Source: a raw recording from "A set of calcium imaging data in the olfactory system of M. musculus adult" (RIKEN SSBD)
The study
In vivo two-photon GCaMP imaging of the adult mouse olfactory system, from sensory neurons to mitral/tufted (M/T) cells, comparing activity during nasal airflow and during odors at several dilutions.

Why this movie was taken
It is one of many recordings, a full-field odor trial with guaiacol 1:1000 (dilution inferred from the file name). The mouse is tracheotomized, with artificial sniffing, one cycle per 0.6 s (inferred). GCaMP3 reports calcium in M/T cells (dendrites in glomeruli, inferred). Both panels show the same 509 x 509 µm field, 1.99 µm per pixel. Left: fluorescence in gray, fixed contrast. Right: dF/F against the mean of 48-53 s, 4 µm blur: black no change, red +30%, yellow +80%, white +150% or more, blue -25%, cyan -50%. 88 frames, 0.429 s apart, cover 39.9 to 77.3 s of an 81 s recording. Odor onset is not recorded; about 55 s is inferred from other trials of the series; offset is not given. Limits: 3-frame running mean, no motion or bleaching correction, detector offset not subtracted; sniffs are not resolved and fast flicker or banding may be aliasing.

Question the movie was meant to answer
Does calcium signal in this field change around the presumed odor period, and if so where, when, in which direction and for how long?

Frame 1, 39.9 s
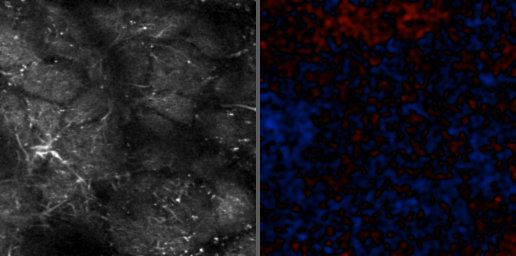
The field is most likely the glomerular layer of the olfactory bulb, where M/T cells send their apical dendrites into glomeruli and branch into tufts. Each glomerulus collects axons from sensory neurons that express the same odorant receptor. Those axons release glutamate onto the tufts, the M/T cells depolarize, and calcium enters through voltage-gated channels and NMDA receptors, which GCaMP3 reports. Periglomerular and short-axon cells restrain this drive, so an odor can raise calcium in some glomeruli and lower it in others. Airflow alone can also drive sensory neurons, some of which are mechanosensitive in other work, so the artificial sniffs may set a resting rhythm. Guaiacol will test which glomeruli respond on top of that.

The M/T cells are now at baseline, about 15 s before the presumed odor. Their neuropil forms rounded, finely textured domains, probably glomeruli, separated by dim gaps that may hold vessels and unlabeled cells. Thick dendrites converge on one especially bright branched structure. Calcium is near its reference level nearly everywhere, with no glomerulus standing out. One edge band is modestly higher and one group of domains slightly lower; this could be ongoing airflow-driven activity, but a band along the scan lines could equally be aliased sniffing or slight tissue movement.

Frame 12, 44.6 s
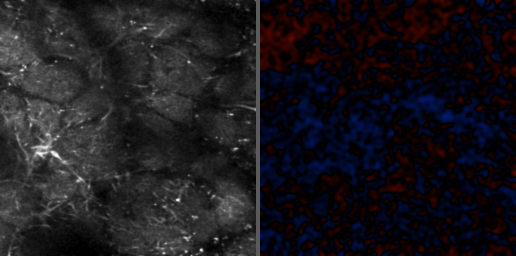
The M/T cells remain at rest, with weak calcium fluctuations that come and go and no sustained response. Around 40.8 s and again near 42.5 s, calcium rises slightly in the large glomerulus with many bright fibers and in its small, bright neighbor, then falls back toward reference by 44.6 s. These rises partly follow the glomerular outlines, which gives some support to real shared activity: M/T tufts in one glomerulus receive the same sensory input and are coupled to one another in other work, so they would tend to rise together. Airflow or spontaneous bursts could supply that drive.

Other changes still form broad bands across several domains, including the current division between slightly raised and slightly lowered regions, so aliased sniffing remains a good alternative. One thin dendrite brightens by about 10% between roughly 42 and 44 s, with no darkened strip beside it, so a brief calcium event in that process is likelier than a tissue shift. The bright branched dendrites keep their form. An odor response will have to outlast or exceed this baseline variation.

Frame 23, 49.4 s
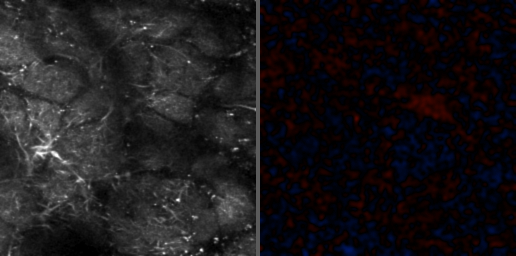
The M/T cells are still at rest, but one glomerulus shifts on its own. In the small wedge-shaped glomerulus just below a larger domain, calcium lies slightly below reference at 44.6-45.5 s, returns toward it, and is modestly above it at 48.5 and 49.4 s. The rise fills the glomerular outline while its neighbors stay flat or dip, so tissue movement or a scan-line band explains it poorly. Its tufts probably share a slow change in sensory drive or local inhibition. It precedes the presumed odor, so spontaneous or airflow-driven activity is likelier than guaiacol, although the odor onset is inferred.

The small, bright glomerulus beside the fiber-rich one rises near 45.5, 46.8 and 48.5 s and falls between. That spacing of about 1.5 s is what 0.6 s sniffs would give when sampled every 0.43 s, which strengthens the case for aliased, sniff-locked activity there. Elsewhere calcium only flickers, and the 48-53 s reference now includes these frames, which favors values near zero.

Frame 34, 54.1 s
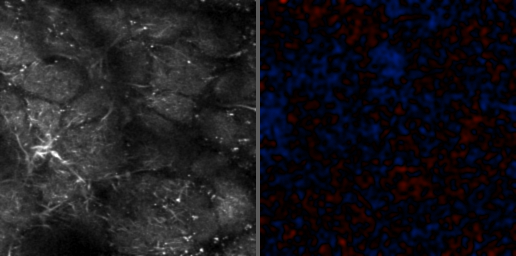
The M/T tufts of the wedge-shaped glomerulus reverse their earlier rise, so its resting calcium moves both ways. It returns to near reference by 50.2-51.1 s, is clearly below it at 51.9 and 52.4 s, weakens at 53.2 s and is about level at 54.1 s. The dip again fills the glomerulus while its immediate neighbors stay nearly flat. With the earlier low near 45 s, this makes a low-high-low swing over about 7 s, too slow for the 1.5 s alias of the sniffs. The tufts probably share slow changes in sensory input or in periglomerular inhibition, with calcium clearance lowering GCaMP3 when drive weakens; the recording cannot separate these.

The small domain beside the fiber-rich glomerulus and those at the opposite edge of the field dip slightly at 53.2-54.1 s, alongside broader banding that may be aliasing. No glomerulus shows a lasting rise, as expected if guaiacol has not yet arrived.

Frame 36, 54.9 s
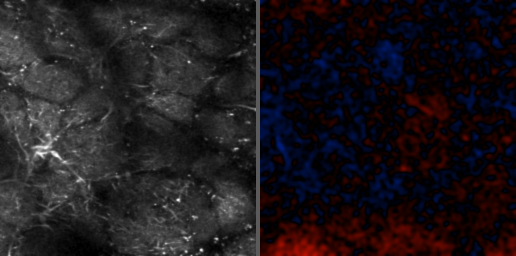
The M/T cells may be starting to respond: calcium rises in several places at 54.9 s, close to the inferred odor time. The wedge-shaped glomerulus, level at 54.1-54.5 s, is now modestly above reference, as is the dim tissue below it. It also swung this far without odor, so guaiacol-driven input is only one candidate.

A stronger rise appears across the field edge opposite the wedge's larger neighbor, through the lower part of the fiber-rich glomerulus and beyond. It peaks over a dim gap, where a small absolute change gives a large dF/F, and crosses glomerular borders. It could be out-of-focus neuropil activating, or a shared drive caught only in the last-scanned lines; aliasing or movement remain possible.

Meanwhile, a dim domain beside the larger neighbor stays slightly below reference from 54.1 to 54.9 s. Its tufts may be receiving less drive or more inhibition, but the dip began before the rise, so odor-evoked suppression is unproven.

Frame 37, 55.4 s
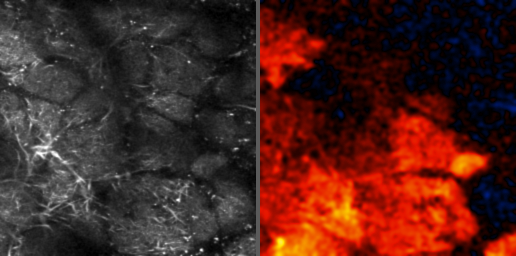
The M/T cells now respond strongly in a subset of glomeruli, close to the presumed guaiacol onset. Calcium rises about 20-50% in the fiber-rich glomerulus, the dim glomerulus below the wedge, the domains around the branched dendrites' lower end and glomeruli at two corners of the field. A small glomerulus beside the dim one rises most clearly and now emerges in raw fluorescence. These rises stop at glomerular borders, leaving dark gaps, so movement or banding explains them poorly. Guaiacol probably activates several receptor types, whose sensory axons release glutamate onto the tufts.

The wedge rises by about 13%, modest but above the 5% reached in its resting swings, so it too may receive weak drive. Its larger neighbor and the fiber-rich glomerulus's small, bright neighbor stay flat or dip slightly; weak input or lateral inhibition could explain this. The earlier edge rise now looks like the response's start, caught in the last-scanned lines. Frame averaging blurs the exact onset.

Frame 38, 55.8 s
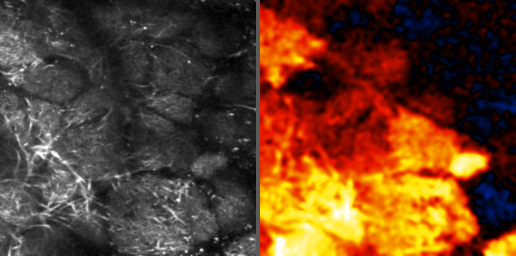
The M/T cells' odor response roughly doubles in 0.43 s and recruits more tissue. Calcium reaches about 60-110% in the fiber-rich glomerulus and the domains around the lower branched dendrites, and as much in the small glomerulus beside the dim one. All were already active, so sensory glutamate probably keeps driving tufts faster than they clear calcium; the running mean may be spreading a steeper onset over these frames.

Weaker rises now fill domains around the upper branched dendrites and one beside the wedge's larger neighbor. Thin dendrites there rise above their surroundings, consistent with spikes spreading along apical dendrites, as known from other work, though slight movement could contribute.

An oval glomerulus next to a strongly active corner glomerulus stays near reference, so it receives little drive or is held back. The fiber-rich glomerulus's small neighbor sinks slightly further, to about 6% below reference. Such sharp borders fit receptor-specific input.

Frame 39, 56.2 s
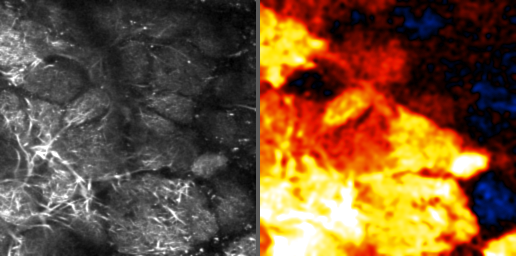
The M/T cells of one more glomerulus join the odor response. A small elongated glomerulus, between the upper branched dendrites and the silent oval one, was barely above its surroundings at 55.8 s and now stands at about 60-80%. The rise fills its outline, and its fibers brighten in raw fluorescence, so movement is an unlikely cause. Its late start probably reflects a less sensitive receptor, reached as guaiacol builds up over successive sniffs, or slower relay through external tufted cells. The running mean should dilute its first frames, so the true step may be larger.

Glomeruli already active keep climbing, the domains around the lower branched dendrites fastest, reaching the 150% display limit in places. The fiber-rich glomerulus gains less, perhaps as calcium entry and clearance begin to balance.

The oval glomerulus stays near reference between two active neighbors, arguing against spillover of excitation. The fiber-rich glomerulus's small neighbor stays below reference in a more continuous patch, compatible with lateral inhibition, though lost resting drive would look alike.

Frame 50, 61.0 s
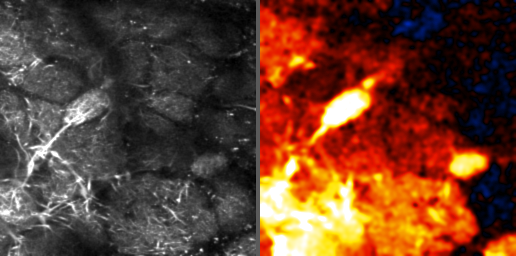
The M/T cells' responses now diverge: one glomerulus holds its calcium high while most others decline. The late-joining elongated glomerulus passes the 150% limit by 57.1-58.0 s and stays at about that level through 61.0 s, although the ceiling hides any slow sag. A thick process leaving it also brightens in raw fluorescence and reaches into the branched structure, so this is probably its bundle of apical dendrites, carrying calcium from repeated spiking toward the somata.

The dim glomerulus below the wedge falls from about 75% to 40% mainly between 56.7 and 58.0 s, then slowly to about 20%. The corner glomerulus beside the oval one drops similarly, from about 95% to 40%, the fiber-rich glomerulus more gradually from about 90% to 50%. The domains around the lower branched dendrites stay strong, but their raw fluorescence is already sinking. Glutamate input itself adapts in some glomeruli and builds up in others in other work [PMC8059884], so uneven sensory drive could suffice; periglomerular feedback is an alternative.

The fiber-rich glomerulus's small neighbor stays about 9% below reference until 58.4 s, then recovers to about 2-3% below. A small domain at the field edge beyond the wedge's larger neighbor dips too. Both dips fit lost resting drive or inhibition that is strongest near the response's peak.

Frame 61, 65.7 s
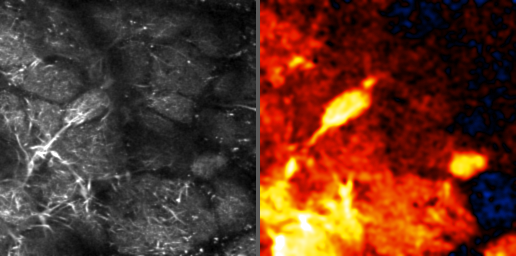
The M/T cells remain active, but their drive is now waning in nearly every responding glomerulus. In the elongated glomerulus, calcium drops out of its plateau: parts fall below the 150% limit from about 61.5-62.5 s, and by 65.7 s it is near 105%. Its dendrite bundle eases from about 53% to 39%. The domains around the lower branched dendrites fall from about 110-135% to 80%, the small glomerulus beside the dim one from about 105% to 80%, and the fiber-rich glomerulus from about 50% to 40%. The large domain beneath the elongated glomerulus instead holds near 25%, so uniform bleaching cannot explain the pattern.

In cortical slices GCaMP3 loses half its signal within about 0.2 s after a short spike train [PMC3465963], so this slow decline implies continuing calcium entry, probably from spiking under persisting guaiacol. Receptor adaptation and feedback inhibition of sensory terminals could weaken it gradually; slow odor washout would look similar.

The oval glomerulus does the opposite, climbing slowly from about 11% to 19% as its neighbors fade: weak drive may be building there, or inhibition easing. The fiber-rich glomerulus's small neighbor stays a few percent below reference almost throughout. A dip this long is not aliasing, and fits reduced resting drive or lateral inhibition.

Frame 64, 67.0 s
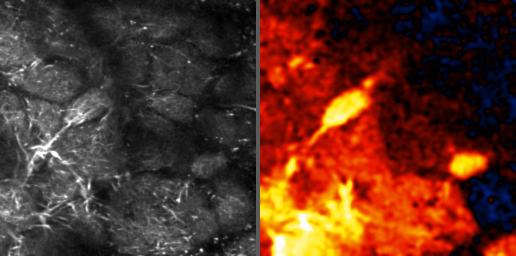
The M/T cells keep a slowly fading response in their active glomeruli, while weakly raised tissue elsewhere returns toward rest. In the elongated glomerulus calcium settles near 95-100%, and its dendrite bundle stays raised. The small glomerulus beside the dim one slips to about 75%, and the domains around the lower branched dendrites barely change. Such persistence still implies continuing spiking, though the frames cannot say whether guaiacol or slow washout sustains it.

The wedge sinks from about 15% to 6%, and its larger neighbor to reference, by 67.0 s. The large domain beneath the elongated glomerulus instead edges up to about 30%, so a sharp border now separates it from the dim tissue beside it. Weak drive probably fell in one but not the other; aliasing could contribute to so small a change.

The oval glomerulus keeps its slow climb, at about 20%. The fiber-rich glomerulus's small neighbor stays about 5-7% below reference, so its suppression lasts as long as the strong responses do.

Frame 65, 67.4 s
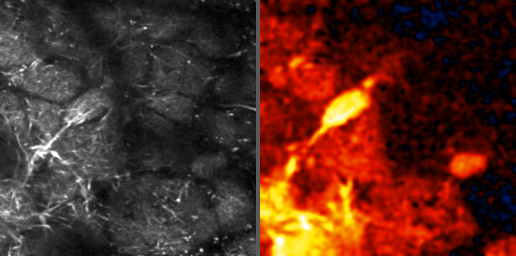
The M/T tufts of several glomeruli abruptly lose drive. In the small glomerulus beside the dim one, calcium falls from about 75% to 45% in a single frame across its whole outline, and its raw fluorescence dims. Since the running mean softens steps, the underlying drop is probably steeper. The fiber-rich glomerulus falls from about 36% to 22%, and the lower branched-dendrite domain next to it from about 75% to 50%. The elongated glomerulus and the lower domain farther from the fiber-rich one hold, so neither bleaching nor a scan-line band explains it.

Guaiacol may have just ended: sensory glutamate release would stop first where binding is weak, leaving GCaMP3 to decay, while stronger inputs or recurrent excitation keep other tufts spiking. Sudden local inhibition is an alternative, but less likely to strike several separate glomeruli at once. The oval glomerulus, already slowly rising, steps up from about 22% to 28%, and the fiber-rich glomerulus's small neighbor climbs from about 5% below reference to reference. Both could be released from inhibition, though one frame cannot exclude flicker.

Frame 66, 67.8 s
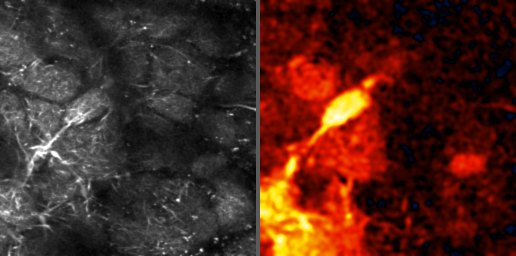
The M/T cells are losing drive in more glomeruli, which strengthens the idea that guaiacol has just ended. Calcium in the fiber-rich glomerulus falls from about 22% to 8% across its outline, the small glomerulus beside the dim one drops again, to about 30%, and the lower domain next to the fiber-rich glomerulus falls to about 30% too. The corner glomerulus beside the oval one fades from about 20% to 12%. Successive falls fit one sharp loss of input spread out by the running mean and GCaMP3 decay. The elongated glomerulus, its dendrite bundle and the far lower domain stay high. Glutamate input to some glomeruli outlasts the odor in other work [PMC8059884], so lingering drive is a good candidate; continued spiking or slow calcium clearance are others.

The fiber-rich glomerulus's small neighbor does the opposite, rising from reference to about 9% above while sharing scan lines with it, so a band cannot explain both. It had been held below reference during the response, so this looks like release from lateral inhibition or return of resting drive, although the level itself is still within its sniff-linked flicker.

The oval glomerulus reaches about 31% as tissue around it fades, making single-frame flicker less likely; disinhibition or an off-response is possible.

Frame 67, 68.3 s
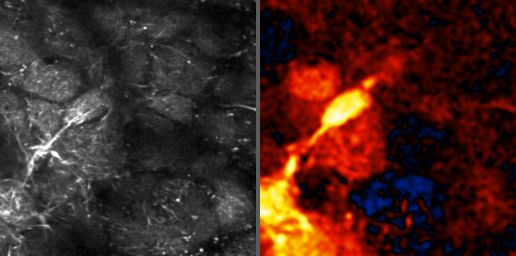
The M/T tufts of the first glomeruli to lose drive now reach rest, as expected if guaiacol has ended. Calcium in the fiber-rich glomerulus averages near reference, with patches of its upper part about 5-10% below. The corner glomerulus beside the oval one also falls from about 12% to just below reference. Such dips may be a post-odor undershoot: adapted sensory neurons respond less to airflow, or lingering inhibition or afterhyperpolarization holds the M/T cells below resting spiking. Aliased sniffing could still produce dips this small, so they must last.

The small glomerulus beside the dim one loses most of its remaining 30%, nearly completing its collapse in about 1.3 s. Averaging alone takes that long, so calcium and the indicator can clear quickly here. The lower domain next to the fiber-rich glomerulus fades to about 10%.

As these fall, others rise together: the oval glomerulus reaches about 34%, the fiber-rich glomerulus's small neighbor about 13%, and the far lower domain climbs from about 73% to 84%, while the elongated glomerulus holds slightly above its level before the drop. A shared release from inhibition driven by the now silent glomeruli would do this; separate off-responses are an alternative.

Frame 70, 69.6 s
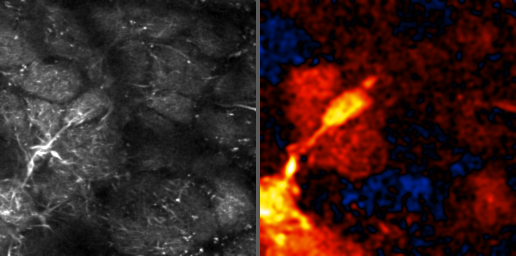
Odor-driven calcium keeps draining from the active M/T tufts, while tufts that guaiacol hardly excited stay raised, as a network rebound would predict. The elongated glomerulus falls steadily from about 108% to 70%, and the large domain beneath it fades too. The far lower branched-dendrite domain falls less, from about 85% to 77%, so residual odor or recurrent spiking probably still drives it, whereas the lower domain next to the fiber-rich glomerulus is back at rest.

Patches in the upper fiber-rich glomerulus stay 5-10% below reference, nearly one 1.5 s alias cycle, and the corner glomerulus beside the oval one sits about 5% below across its outline. Both responded to guaiacol, which favors a true undershoot. The dim glomerulus stays at reference.

The oval glomerulus eases from about 34% to 26%, and the neuropil between it and the dendrite bundle stays raised at about 22-28%. The fiber-rich glomerulus's small neighbor climbs to about 17% by 69.6 s, its clearest rise so far and beyond its resting flicker of up to 9%. Released lateral inhibition or off-excitation could explain both.

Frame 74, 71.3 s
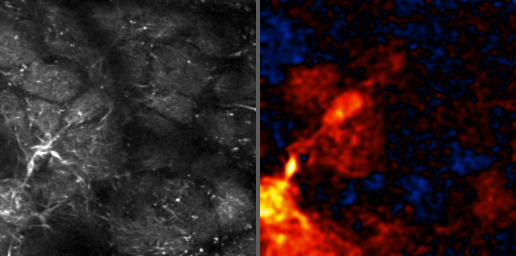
The M/T tufts of the elongated glomerulus now lose drive quickly. Its calcium falls from about 70% to 45% by 70.4 s, then more slowly to about 35%. Its dendrite bundle fades alongside, as expected if fewer spikes travel along those dendrites. A time constant of 2-3 s is still slower than GCaMP3 decay alone, so input or recurrent spiking is probably tapering. A small spot near the bundle's entry stays higher, perhaps a thick dendrite. The far lower branched-dendrite domain declines only from about 77% to 65%, so its drive persists after its neighbor's fails.

The rebound is transient: the oval glomerulus falls to about 14%, the neuropil between it and the bundle to below 10%, and the fiber-rich glomerulus's small neighbor eases to about 10%. That fits a brief off-response or disinhibition better than baseline drift. The fiber-rich glomerulus's dip breaks into smaller patches after about 3 s. The corner glomerulus beside the oval one stays 5-7% below reference, and the small glomerulus that collapsed sinks about 7% below, so a slow undershoot follows strong excitation in some tufts. The weak rise beyond the elongated glomerulus's tip is what remains of that domain's odor response.

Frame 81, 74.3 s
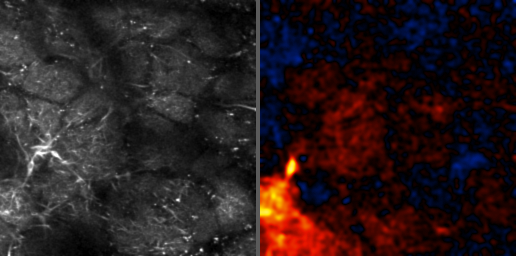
The M/T tufts of the elongated glomerulus now finish their response. Calcium falls from about 35% to 25% by 72.6 s, then to about 11% by 74.3 s, leaving the glomerulus hardly distinct from the large domain beneath it. Its dendrite bundle fades slightly earlier, as expected once spiking no longer carries calcium along the dendrites. The smooth tail suggests that residual input or recurrent excitation runs down rather than stopping abruptly. The far lower branched-dendrite domain declines only from about 65% to 53%, so persistent drive or slow clearance there is largely local.

The oval glomerulus keeps fading, to about 6%, nearly completing a transient rebound. The small glomerulus beside the dim one stays about 7-8% below reference throughout, and the corner glomerulus beside the oval one about 4-7% below. Both were strongly driven earlier and both dips outlast any alias cycle, which supports a true undershoot.

The wedge-shaped glomerulus dips at 72.6 s, then rises to about 10% by 73.9 s, brightening in raw fluorescence too. This resembles its pre-odor swings, though faster, so its resting variation probably continues independently of guaiacol.

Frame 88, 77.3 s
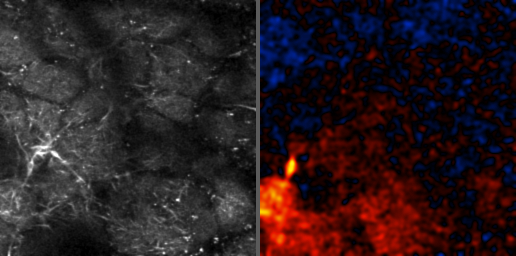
The M/T tufts of the fiber-rich glomerulus may be becoming active again, well after the odor-driven rise. Calcium is near reference until 76.4 s, then climbs to about 8% across its outline and 11% in its lower part by 77.3 s. Renewed airflow drive or recovery from its undershoot could explain this, but so small a rise in the last two frames could equally be flicker.

The other responses keep settling. The elongated glomerulus returns to within a few percent of reference, the large domain beneath it is below 10%, and the undershoot in the small glomerulus beside the dim one halves to about 4%. The corner glomerulus beside the oval one is still about 5% below reference, nearly 9 s after it crossed. The far lower branched-dendrite domain still stands at about 40%, over 20 s after onset, so its drive or clearance is exceptionally slow; lingering guaiacol is possible. The wedge's rise vanishes by 75.2 s, consistent with its pre-odor swings. A bright spot on a thick dendrite above that domain has stayed raised since the odor response began and is still near 70%; the tissue does not shift, so this is probably the same slow calcium within a dendrite of the persistently active tufts.

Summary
Sensory axons expressing one receptor converge on each glomerulus and excite M/T tufts with glutamate, while local interneurons restrain them. GCaMP3 reports the resulting calcium. From 39.9 to 54.5 s, M/T tufts only fluctuated around rest. At 54.9 s calcium rose at one field edge, caught in the last-scanned lines; by 55.4-56.2 s several glomeruli were strongly active within sharp borders, as receptor-specific input predicts. The small elongated glomerulus joined about 0.8 s after the first and, with its dendrite bundle, stayed high until about 62 s, while the dim and corner glomeruli faded from about 57 s. This suggests differing adaptation or build-up of drive. At 67.4-68.3 s the small glomerulus beside the dim one, the fiber-rich one and the lower domain next to it collapsed together, probably because guaiacol ended. As they fell, the oval glomerulus and the fiber-rich one's small neighbor stepped up, then faded. The elongated glomerulus declined to near rest by about 74-77 s. At 77.3 s the far lower branched-dendrite domain was still about 40% above reference, and the corner glomerulus a few percent below.

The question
Yes, calcium changes around the presumed odor period. M/T tufts in several glomeruli rise from 54.9-55.4 s, often by 60-150% or more, and stay raised for about 12 s, though mostly declining. The frames at 55.4-56.2 s show recruitment, 65.7 s the late pattern, and 67.4-68.3 s the sharp fall. Slower glomeruli last beyond 70 s, and one domain past 77.3 s. Decreases are weaker: the fiber-rich glomerulus's small neighbor lies up to 9% below reference almost throughout the response, and after it the corner glomerulus and the small one beside the dim glomerulus lie 5-8% below for several seconds. A second guaiacol trial of this field shows the same glomeruli rising, collapsing and rebounding within about a frame of these times, so the changes follow a timed stimulus rather than chance or aliasing. The movie answers where, when and which direction well for large rises. It answers less for small changes: odor times are unrecorded, and no odor-free trial shows what airflow alone would do.

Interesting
First, neighboring glomeruli switch off very differently: one collapses in about 1.3-1.7 s, while the far lower branched-dendrite domain decays with a time constant near 12 s. Glutamate input that outlasts the odor, known from other work [PMC8059884], recurrent spiking or slow clearance could do this. I am confident of the difference, not the cause; imaging sensory terminals and M/T tufts together, with odor concentration measured, would separate input from circuit.

Second, the oval glomerulus climbs slowly to about 20% during the response, then steps to about 33% as others collapse, and fades. The fiber-rich glomerulus's small neighbor goes from about 5% below reference to 10-15% above at the same time. Release from lateral inhibition is one reading; in other work M/T suppression mostly mirrors reduced glutamate input [PMC8059884], so returning sensory drive is another. I am confident that the steps are real, since they repeat; local GABA receptor block or glutamate imaging would test the cause.

Third, the wedge-shaped glomerulus swings between about 8% below and 5% above reference over 7 s before odor, and again, faster, near 73 s. Slow airflow drive or inhibition may be responsible. My confidence is low to moderate; faster imaging with airflow stopped would exclude aliasing and test airflow dependence.

